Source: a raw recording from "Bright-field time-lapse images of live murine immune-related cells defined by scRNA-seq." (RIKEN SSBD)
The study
The depositors filmed single live mouse cells without labels, then isolated each with an automated cell picker and used single-cell RNA sequencing to assign its type. One set covers three cell lines (T cell, leukemia, hematopoietic progenitor), apparently imaged as a mixture (inferred from the file name); another covers primary blood CD4+ T, CD8+ T and B cells.

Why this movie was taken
It is one of many recordings linking a cell's bright-field appearance over time to its sequenced type. This cell was assigned to the hematopoietic progenitor line. Nikon Ti2-E inverted microscope, 20x objective, one focal plane, greyscale transmitted light; brightness is optical contrast and depends on focus, not a reporter. 30 frames, 1 min apart, 0 to 29 min. The field is a 32 x 32 µm crop, enlarged 4x (0.08 µm per pixel as shown), with fixed contrast and no averaging. The crop appears re-centred on the cell in each frame, so travel across the dish cannot be read. No treatment or control is recorded; medium, temperature and substrate are unknown. It was not chosen for any event and may be uneventful.

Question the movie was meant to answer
What do the outline, size and internal bright-field texture of this cell look like over 29 min, and do they change?

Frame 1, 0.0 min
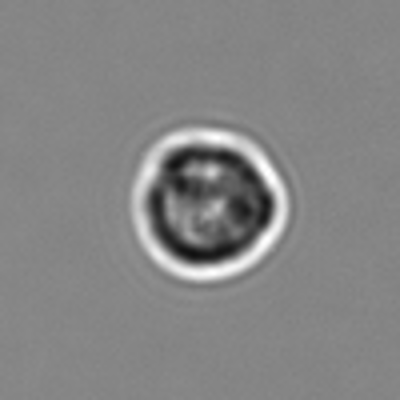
This is a single mouse hematopoietic progenitor, a blood-forming cell that normally divides and gives rise to more specialised blood cells. Its identity comes from sequencing after filming, not from its appearance. Such cells typically have a large nucleus within a thin layer of cytoplasm holding mitochondria and vesicles. Beneath the membrane, a contractile actin-myosin cortex holds the cell round when it is not spread on a surface; where the cortex weakens or actin pushes outward, the outline bulges. With no label, contrast comes from differences in refractive index and from focus, so the movie probes shape, size and internal texture rather than any one molecule.

The cell now looks intact and rounded, about 10–12 µm across, with a smooth, sharply refracting edge that suggests its membrane is holding. It is not perfectly round: one side comes to a blunt shoulder, and a shallow indentation lies on the opposite flank. The shoulder could be a small cortical protrusion or a bleb, and one frame cannot separate these. Dense patches and brighter spots fill the interior, probably organelles and nuclear structure overlapping in projection; no nuclear boundary can be assigned confidently. There is no cleavage furrow, extended tail or broad lamella, so the cell shows no sign of cytokinesis or strong migratory polarity.

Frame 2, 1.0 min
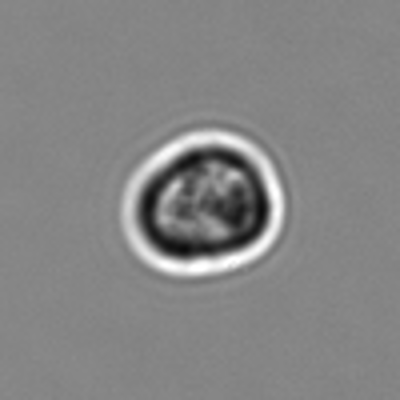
The cell's cortex is probably remodelling on a timescale of a minute or less. The blunt shoulder has rounded off and the indentation on the opposite flank has filled out into a broad, smooth bulge, leaving the cell slightly oval, with flatter sides and a faint new dent along one of them. Its overall projected size is about the same, so it seems to have redistributed its contents rather than swollen or shrunk. Local changes in actin-myosin tension could do this by pushing cytoplasm from one side toward another.

The internal patches have also rearranged, with dense material now gathered mainly toward the side where the shoulder was. That could be organelles shifting as the cell deforms, but a loosely attached cell rolling would also change both outline and texture, and one-minute sampling cannot separate the two. The short life of the shoulder fits a bleb or small protrusion being retracted, without proving it. The edge stays continuous, and there is still no cleavage furrow.

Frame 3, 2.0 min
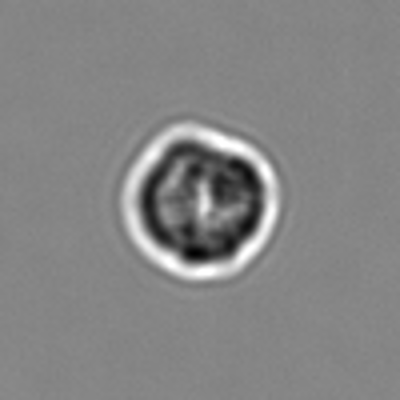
The cell's cortex keeps changing shape locally rather than settling into a sphere. The oval of a minute ago has become more equal in length and width, with a blunt bulge bordered by a shallow dent, and a second, broader bulge on the opposite side between two shallow dents. Projected size is roughly unchanged, so net swelling or shrinkage is unlikely. Uneven actin-myosin tension probably explains this: stiffer stretches pull inward while softer ones yield to internal pressure. Neither bulge is a clear, rounded bleb, and actin-driven ruffling remains possible.

Inside, a bright elongated streak now lies near the centre, with dense patches around it and an especially dark one at the base of the broader bulge. The streak could be a nuclear fold or a gap between organelles, but a change in focus or orientation could also produce it. Several separate dents forming within a minute favour active deformation over rolling alone, though both may contribute. The dents do not form a cleavage furrow.

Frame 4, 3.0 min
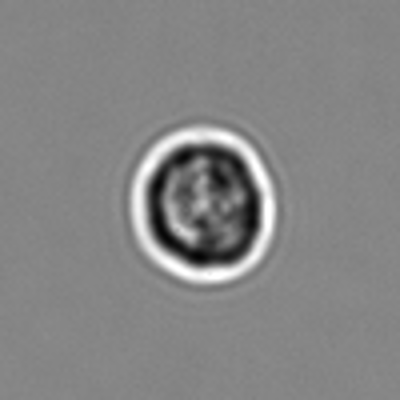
The cell's cortex has pulled the outline back toward a smooth, compact oval. Within a minute the blunt bulge has gone and the dents beside both bulges have largely filled out, leaving only slightly flattened stretches on two flanks. Actin-myosin probably reassembled under the bulging membrane and evened out the tension, as when blebs in other cells retract over 1–2 min (PMC4632591), though withdrawal of a small actin-driven protrusion would look similar. The cell is about 8% narrower with little change in length; it may have become taller as it rounded, but the dark rim is also broader and more even, so a focus shift could contribute and volume loss cannot be inferred.

Inside, the central streak has faded into a patchy band, and the dense patch beside it lies further counterclockwise. The interior as a whole matches the previous minute best after a counterclockwise turn of about 25°, so the loosely held cell, or its contents, probably turned somewhat while the outline relaxed. Such a turn does not explain the loss of the bulge and its dents, so cortical remodelling is still needed.

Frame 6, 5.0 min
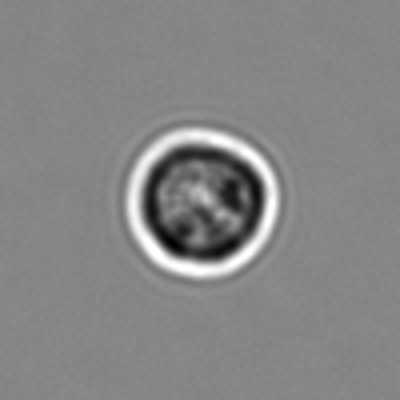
The cell keeps remodelling its cortex while its projected size rises and falls by about 5%, so it is mainly moving its contents around rather than steadily gaining or losing volume. It first broadened by about a tenth across its former short axis, so the direction of elongation switched within about a minute. It then relaxed to its present nearly round outline, with one flattened flank and a slight dent on the opposite side. Shifting actin-myosin tension, with internal pressure pushing softer stretches outward, probably drives this.

The dense patch beside the central bright band seems to persist. The interior hardly turned while the cell broadened, so rigid rotation does not explain that shape change. Over the next minute the interior matches best after a clockwise turn of about 35°: the dense patch lies closer to the membrane, another dense patch has shifted the same way around the cell, and the band now runs obliquely. This suggests that the cell, or its contents, partly turned, with some internal rearrangement. Tilt or refocusing may also contribute. No furrow or lasting polarity has appeared.

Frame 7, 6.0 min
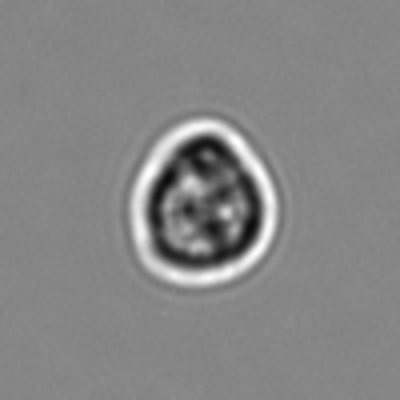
The cell has broken its near-round symmetry within a minute, drawing one end into a blunt, tapered dome while the other stays broad. Its greatest length is about a tenth larger and it is slightly narrower across the dome axis. Its projected size is about 5% larger, a rise no bigger than the swings of the previous minutes, so it has probably redistributed its contents rather than swollen, perhaps flattening a little as it deformed. The flanks leading to the dome are straightened, as expected if a contractile cortex squeezed cytoplasm toward a softer end. Actin pushing that end outward could look similar.

The dome holds a bright spot and dense material near its base, unlike the clear, organelle-free bulge typical of a fresh bleb in other cells. It looks more like a deformation of the cell body.

The large dense patch near the membrane and the oblique band can no longer be traced; several smaller patches are scattered instead. Such extensive rearrangement keeps rolling or tilt plausible, perhaps revealing an already asymmetric profile. One tapered frame does not establish migratory polarity, and no cleavage furrow crosses the cell.

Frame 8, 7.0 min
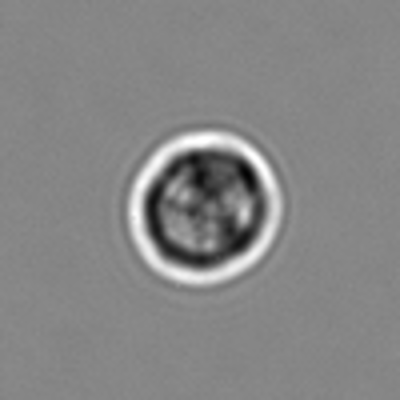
The cell has withdrawn its tapered dome within a minute and is nearly round again. It shortened by just under a tenth and broadened slightly at similar projected size, so the dome's contents probably flowed back into the body. Cortical actin-myosin tightening over the dome could do this, as in bleb retraction in other cells, though collapse of an actin-driven push would look similar. Its brief life argues against a stable migratory front.

Several internal landmarks seem to keep their relative places: dense patches near the dome's base, left of centre and near the opposite flank, plus the bright spots beside that flank and at the broad end. The flank spot now lies closer to the membrane and looks stretched. This favours deformation over a large roll for this minute, though tilt may contribute. The dome's bright spot is gone, leaving a more uniform grey zone beneath the rounded edge. This could be organelle-poor cytoplasm, but the softer internal contrast also allows a focus change.

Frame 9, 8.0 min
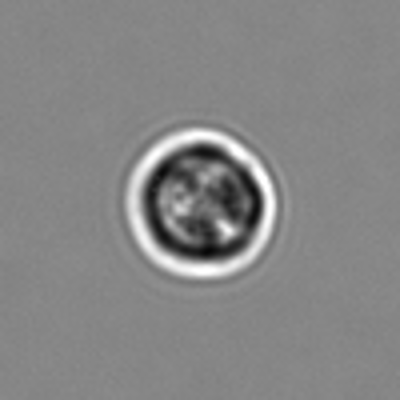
The cell's cortex has rounded the body further while pulling in at one small site, leaving a shallow notch on the shoulder beside the former dome. Projected size is about 4% smaller than in the last frame. The notch could be a stretch of stiffer actin-myosin, or the edge of a small bulge forming or retracting next to it. It is too shallow and one-sided to suggest a cleavage furrow.

The interior seems to have turned clockwise by about 50°. One such turn carries the bright flank spot to its new, wedge-shaped position and brings dense and bright patches across much of the cell into register, whereas without a turn the two textures do not match at all. A loosely held cell rolling in place, or its contents turning inside the cortex, could do this. The match is incomplete: the organelle-poor grey zone suggested beneath the dome is not recognisable at its expected place, and bright patches on the opposite flank have no clear earlier counterpart. Some tilt or flow probably contributes. The more even rim and sharper flank spot also fit a focus change, so the rearrangement cannot be credited to cytoplasmic flow alone.

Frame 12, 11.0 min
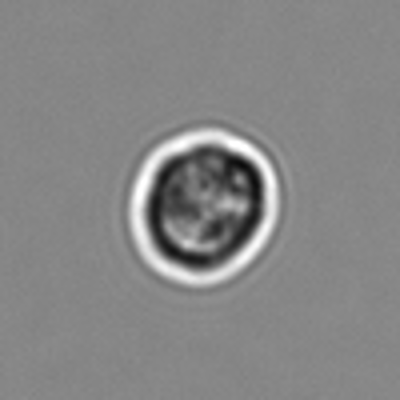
The cell turned one way and then back while deforming locally at nearly constant projected size. By 9 min the notch had become a flattened flank, while the wedge-shaped bright spot and two dense patches had shifted clockwise together by roughly 25°. Partial in-plane turning, probably in a loosely held cell, explains this better than independent organelle movement.

By 10 min the cell had pushed a blunt corner out below that flat stretch. The interior had turned back by no more than about 20°, so the corner is mainly a new local deformation. Softer cortex yielding to internal pressure, or actin pushing, could produce it.

A minute later the cell is slightly longer, with a straight flank leading to a tapered end and a low bulge between two shallow dents at the other. Outline and interior both match the previous minute best after a counterclockwise turn of about 50°, so the low bulge may be the corner carried round and blunted rather than a new protrusion. Between 9 and 11 min the interior turned counterclockwise by roughly 65° in all. The cell therefore seems to rock rather than spin steadily. The match is partial, so tilt may contribute. The dents do not form a cleavage furrow.

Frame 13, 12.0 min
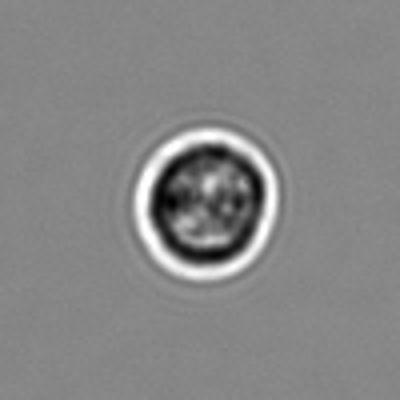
The cell's cortex has evened out again, drawing the body back into a smooth, nearly round outline. Within a minute the low bulge and its two bordering dents have merged into a continuous curve, and the tapered opposite end has become blunter. Actin-myosin probably tightened over the bulge and taper, pushing their contents back into the body. The cell is about 5–7% shorter along its former long axis with its width almost unchanged, so its projected size is about 5% smaller. It may have become taller as it rounded, but the broader dark rim also fits a focus change, so volume loss cannot be inferred.

A bright crescent inside the formerly tapered end seems to keep its place, but the rest of the texture matches the previous minute only weakly, with or without a turn. The dense patch near the crescent is no longer recognisable and a bright patch now lies nearer the centre, so organelles may have shifted locally, or tilt or focus may have changed which ones are seen. Deformation alone would suffice for the outline, but a modest turn cannot be excluded.

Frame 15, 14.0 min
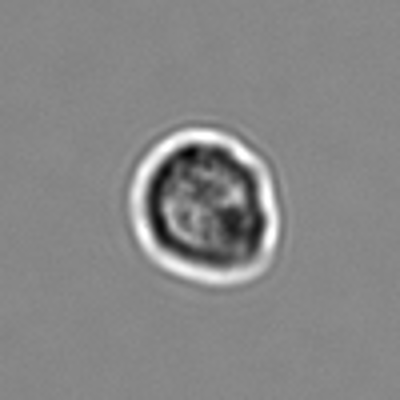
The cell's cortex loses its even tension again, then the cell appears to turn while staying deformed. By 13 min it flattens one side into blunt corners, one of them refracting only weakly, as a thin protrusion or one leaving the focal plane would, and bulges along the adjoining flank, where a dense patch lies. The internal crescent and central bright patch keep roughly their places, so local yielding of the cortex or an actin push explains this better than rolling, though the rest of the texture matches too weakly to exclude a small turn.

By 14 min that dense patch, a dark patch near the opposite edge and the crescent have apparently all shifted clockwise, by roughly 30–50°, which suggests partial in-plane turning of a loosely held cell. The blunt corner now beside the dense patch could be the same bulge, carried round and enlarged, while the flank next to it has flattened between shallow dents. Uneven actin-myosin pull could squeeze contents toward the corner. Projected size is about 7% larger than at 12 min. This reverses the loss seen as the cell rounded, so flattening as it deformed, or focus, explains it as well as swelling. The unequal shifts leave room for tilt or internal flow, and the one-sided dents do not form a cleavage furrow.

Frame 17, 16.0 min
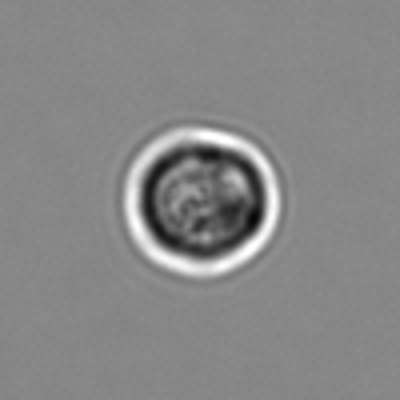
The cell's cortex has taken back the blunt corner and returned the body to a nearly round outline. Most of this happened by 15 min: the corner collapsed and the dents beside it largely filled, leaving one shallow dent where the corner had met the neighbouring flank. By 16 min that dent has relaxed into a flattened stretch, and the cell has become slightly wider and shorter at similar projected size. Actin-myosin probably tightened over the corner and pushed its contents back into the body, though collapse of an actin-driven push would look similar.

The large dense patch that lay beside the corner stays in nearly the same place throughout, so large in-plane turning is unlikely and cortical deformation better explains the rounding. The finer texture around it rearranges each minute, suggesting local organelle movement or slight tilt. By 16 min the broader, more even dark rim and softer internal contrast could reflect a taller cell or a focus change.

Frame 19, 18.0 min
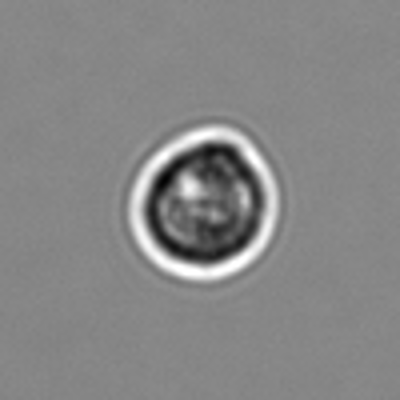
The cell's dense patch shifted counterclockwise while one side of the cortex formed and sharpened a corner. By 17 min the patch lay about 35° further counterclockwise, and the interior as a whole matches the previous minute best after a similar turn, though not strongly. A blunt corner now stood on the flank near the patch, with a flattened flank beside it. Partial turning of a loosely held cell is likely in this minute. The previous apparent turn was clockwise, so the cell may rock rather than spin steadily.

By 18 min the corner stands about 60° further counterclockwise, and a dense patch lies beneath it. The rest of the interior does not follow: a large bright patch has appeared and no single turn aligns the two textures. So one corner carried round by turning cannot be told from one collapsing while another formed; internal flow, tilt or refocusing probably contributes too. The corner is also sharper now, between a straightened flank and a shallow dent, at similar projected size. Uneven actin-myosin pull could squeeze contents into it, or actin could push it out. Its place beside what may be the dense patch from 14 min hints at a recurrently yielding cortical region, but that patch stayed in place at 15–16 min after the earlier corner had gone.

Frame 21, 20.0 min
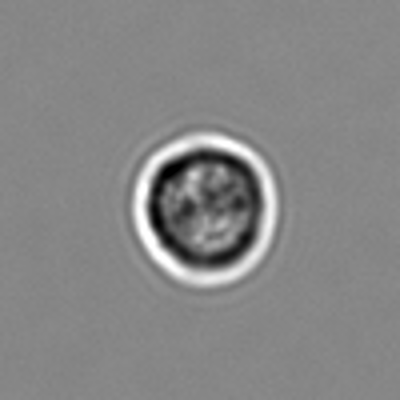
The cell holds its corner for another minute, then its cortex draws the corner back into a nearly round body. At 19 min the protrusion still stands at nearly the same site, beside what may be the same dense patch, but the dent on one side has straightened while a small dent has formed on the other. Shifting cortical tension around the base probably explains this. The crescent along the neighbouring flank may persist, but the rest of the texture no longer matches the previous minute, so contents moved, or tilt or focus changed, beneath a corner that stayed put. Present at 18 and 19 min, and perhaps already at 17 min, the corner outlasted most earlier protrusions, yet it collapsed within a minute, so it did not establish a lasting front.

By 20 min actin-myosin has probably tightened over the corner, while another flank is flattened with a slight dent. Projected size is only a few percent smaller, too little to infer volume loss. The dense patch may persist nearer the centre, but the crescent is gone and dense material lies near its former site, so internal flow, tilt or refocusing probably contributes too.

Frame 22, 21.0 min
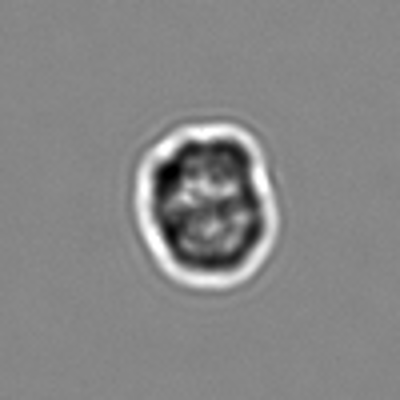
The cell's cortex has broken its even tension again, this time at several sites at once, and has pushed out a broad lobe at one end. Within a minute shallow dents have formed on both flanks at the lobe's base, and a smaller notch marks its tip. The cell is about 8–10% longer with little consistent change in width, and its projected size is about 6–8% larger. Contents moving into the lobe explain its shape, and a cell that flattens as it deforms would cover more area at constant volume; one focal plane cannot exclude some swelling. Actin-myosin tightening around the base could squeeze cytoplasm into the lobe, though actin-driven pushing at the lobe's two shoulders would look similar.

The lobe contains textured, fairly dense material, so it looks like a deformation of the cell body rather than a fresh, clear bleb. A bright band now crosses the cell just below it, and the earlier dense patches can no longer be matched, so internal flow, tilt or refocusing probably contributes. The paired dents are shallow, off-centre and unequal, and do not establish a cleavage furrow; only persistence and deepening would suggest one.

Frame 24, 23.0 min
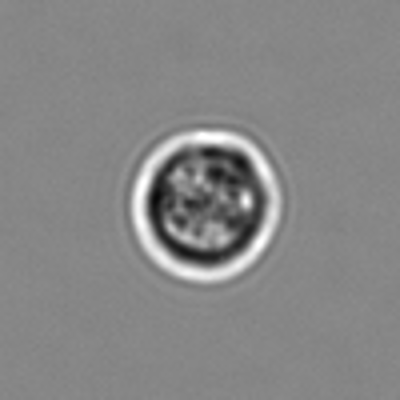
The cell's cortex takes back the lobe in two steps, which argues against the paired dents having been a cleavage furrow. By 22 min the dents have filled and the lobe has narrowed to an off-centre corner beside a straightened shoulder, with overall length almost unchanged. Cortical tension probably evened out on one side while the other still yielded, or actin kept pushing there. The corner encloses a more uniform grey zone, perhaps organelle-poor cytoplasm. The bright band and the dense band beneath it roughly persist, favouring local deformation over a large turn.

By 23 min the cell has shortened by about 8% and broadened by about 5%, becoming nearly round, so actin-myosin probably pushed the corner's contents back into the body. A faint shoulder and a bright arc at the opposite end both lie further clockwise than the corner and arc of a minute before, so turning may contribute. The bands have given way to scattered patches and a bright spot near one flank, which in-plane turning alone cannot explain; internal flow, tilt or refocusing remains possible.

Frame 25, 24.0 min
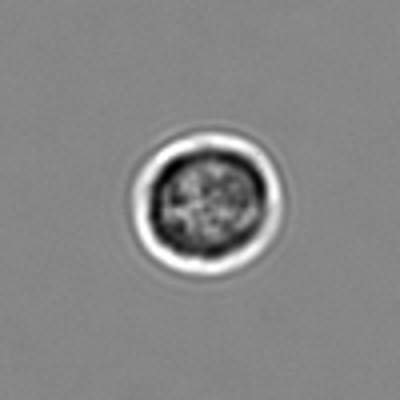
The cell's cortex has evened out the last of the corner, and the body has settled into a slightly flattened oval. The straight flank and faint shoulder left at 23 min are now a smooth curve. The cell is about 7% shorter along its former long axis with its width almost unchanged, so this time the contents have not visibly spread sideways. Actin-myosin tightening may have pushed them upward, making the cell taller. The thicker dark rim and softer internal contrast fit that, but also a focus change, so volume loss cannot be inferred. Slight ripples along the lower edge suggest that cortical tension is still not quite uniform.

The bright spot near one flank has been replaced by an oblique streak about 25° further clockwise. A dense patch on the opposite side may have moved the same way, but further. Partial turning with some tilt or internal flow is possible, but the matches are weak because the bright arc has gone and most of the texture has changed. No furrow or lasting front is present.

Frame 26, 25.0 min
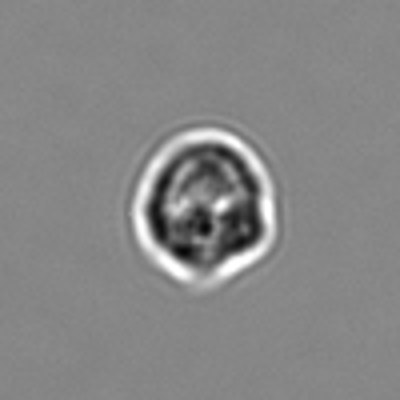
The cell's cortex has broken its even tension again, this time strongly, drawing the body into a pointed tip at one end and a blunt corner on the neighbouring flank. Within a minute the cell has become about 15% longer along the tip's axis, with its width almost unchanged and its projected size about 5% larger. Because the new length is in a tapered end, redistribution of contents explains this better than swelling. Straightened flanks beside the tip, one slightly concave, fit actin-myosin pulling inward while the tip yields, though an actin push could look similar. The edge refracts weakly at the tip, as a thin protrusion or one leaving the focal plane would.

The interior now looks divided: a smoother dome bounded by pale arcs fills the broad end, while dense patches and two bright spots lie toward the tip. The dome could be the nucleus, with organelles gathered behind it, but tilt or refocusing could also reveal this arrangement. The earlier streak cannot be traced. One frame does not establish migratory polarity, and no furrow crosses the cell.

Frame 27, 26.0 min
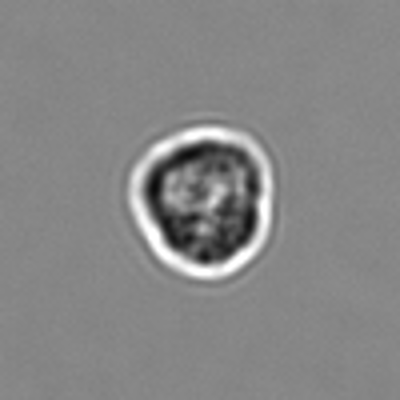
The cell's cortex has taken back the pointed tip within a minute, leaving a broad, rounded end, while a new blunt shoulder has formed on the opposite flank beside a flattened stretch of the broad end. The cell is about 5% shorter with its width almost unchanged. Actin-myosin probably tightened over the tip and the neighbouring corner, pushing their contents into the body and toward the new shoulder. The edge at the former tip refracts strongly again, as expected if a thin protrusion was withdrawn or came back into focus. The tip's brief life argues against a lasting migratory front.

The paler half and the denser half keep their orientation, a shallow dent persists on the same flank, and a bright spot near the centre may persist too, so deformation is likelier than a large in-plane turn. The pale arcs have broken up and the dome is now mottled, which weakens its reading as the nucleus; internal flow, tilt or refocusing could explain that change.

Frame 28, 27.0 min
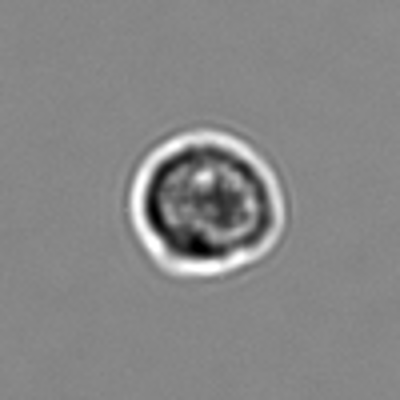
The cell's cortex has let one flank bulge while tightening at the former tip's end, so the direction of elongation has switched again within a minute. The cell is about 5% shorter and 7% broader, with little change in projected size, so contents were probably pushed sideways rather than gained. The straight stretch beside the former tip is now a shallow dent at the base of the new bulge, and the end itself has flattened. This fits uneven actin-myosin pull, with the bulge yielding to internal pressure or being pushed by actin. The single dent is not a cleavage furrow.

A very dense patch lies against the flattened end, near where a smaller dense spot sat before, which argues weakly against a large in-plane turn. The rest of the interior is now a rounded, mottled area partly edged by a pale arc. It could be the nucleus, with organelles packed at its margin, but the two-part layout of the last minutes has gone, so internal flow, tilt or refocusing probably contributes.

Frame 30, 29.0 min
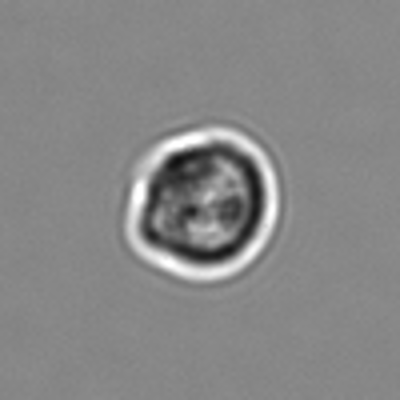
The cell's cortex first evened out, then yielded at a new site. By 28 min the bulge and the dent at its base had gone, leaving a nearly round outline with slightly flattened stretches, so actin-myosin probably pushed the bulge's contents back into the body. By 29 min a blunt corner stands on a different flank, between two shallow dents, while the opposite side stays smoothly curved. Uneven cortical tension could squeeze cytoplasm into it, or actin could push it out. Projected size falls by about 2–3%, then rises by about 8%, the largest one-minute rise in the recording. Flattening as the cell deforms would do this at constant volume, but a focus change or some swelling cannot be excluded.

The mottled area and its pale arc do not persist, weakening their reading as the nucleus. No single turn aligns the interior across either minute, so dense regions cannot be followed; internal flow, tilt or refocusing is possible.

Over 29 min the outline and texture repeatedly change while projected size fluctuates by several percent around about the same value. Most protrusions last no more than a minute or two, with no stable front, furrow or visible rupture: probably a living, restless cortex in a loosely held cell.

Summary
This blood-forming progenitor, typed by sequencing, behaves like a rounded, loosely held cell. In such cells an actin-myosin cortex resists internal pressure, and uneven tension or local actin pushing bulges the outline; neither molecule is visible here. The cell stays about 10–12 µm across while repeatedly deforming and rounding up. A blunt shoulder at 0 min is gone by 1 min. A tapered dome appears at 6 min and is withdrawn by 7 min. Blunt corners form at 10 min and 13–14 min; another stands at 18–19 min, perhaps already at 17 min, and collapses by 20 min. A broad lobe at 21 min narrows to a corner and is nearly gone by 23 min. A pointed tip at 25 min is withdrawn by 26 min, and a new corner stands at 29 min. The interior also seems to rock: it turns clockwise by about 75–80° over 7–9 min, then back by about 65° over 9–11 min, with smaller turns at 2–3, 4–5 and 21–23 min. No cleavage furrow, lasting front or rupture appears.

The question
The movie answers partly. The outline clearly changes: it alternates between nearly round (7, 12, 16, 20, 23 and 28 min) and tapered, cornered or lobed (6, 14, 18, 21, 25 and 29 min). One minute's outline hardly predicts the next, so protrusions may come and go unseen between frames. Projected area averages about 72 µm² inside the bright rim and varies by about 3% (standard deviation), with steps of up to 7–8%. It drifts down by about 4% until 28 min, then returns to its starting value by 29 min. It tends to rise when the outline deforms and fall when it rounds, as expected if the cell flattens and becomes taller, but focus could contribute. Greatest length changes by up to about 10% between frames. One focal plane cannot give height, so constant volume is not shown. Texture also changes, often within a minute. Part of this is turning; organelle movement, tilt and refocusing explain the rest plausibly. No nucleus can be identified reliably. Another progenitor in the dataset is similarly restless, while one leukemia cell keeps a tail throughout, but single examples cannot link shape or texture to type.

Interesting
1. The cortex repeatedly yields and recovers, usually within one or two minutes. Blebs in other cells expand in 10–30 s and retract over 1–2 min (PMC4632591), so the timing fits, yet the protrusions here are mostly textured, not clear. It could be bleb-like contractility, actin ruffling or failed polarisation. Imaging every few seconds with labelled membrane, F-actin and myosin, then inhibiting myosin or Arp2/3, would separate these.

2. A blunt corner stood beside a large dense patch at 14 min and again at 17–19 min. A cortical region might yield recurrently near a particular organelle, but the patch stayed in place at 15–16 min without the corner, and its identity after 17 min is uncertain. Confidence is low. Labelled nucleus, mitochondria and cortex, tracked in three dimensions, would test this.

3. The interior turned clockwise and then back within about four minutes (7–11 min). At 10–11 min the outline turned by a similar angle, which suggests that the whole cell rocked; elsewhere contents may turn inside the cortex. Weak adhesion, the cell's own shape changes or medium flow could drive this. Confidence is moderate for the turning, low for its cause. Surface beads, neighbouring cells as flow controls and adhesive versus non-adhesive dishes would distinguish these.

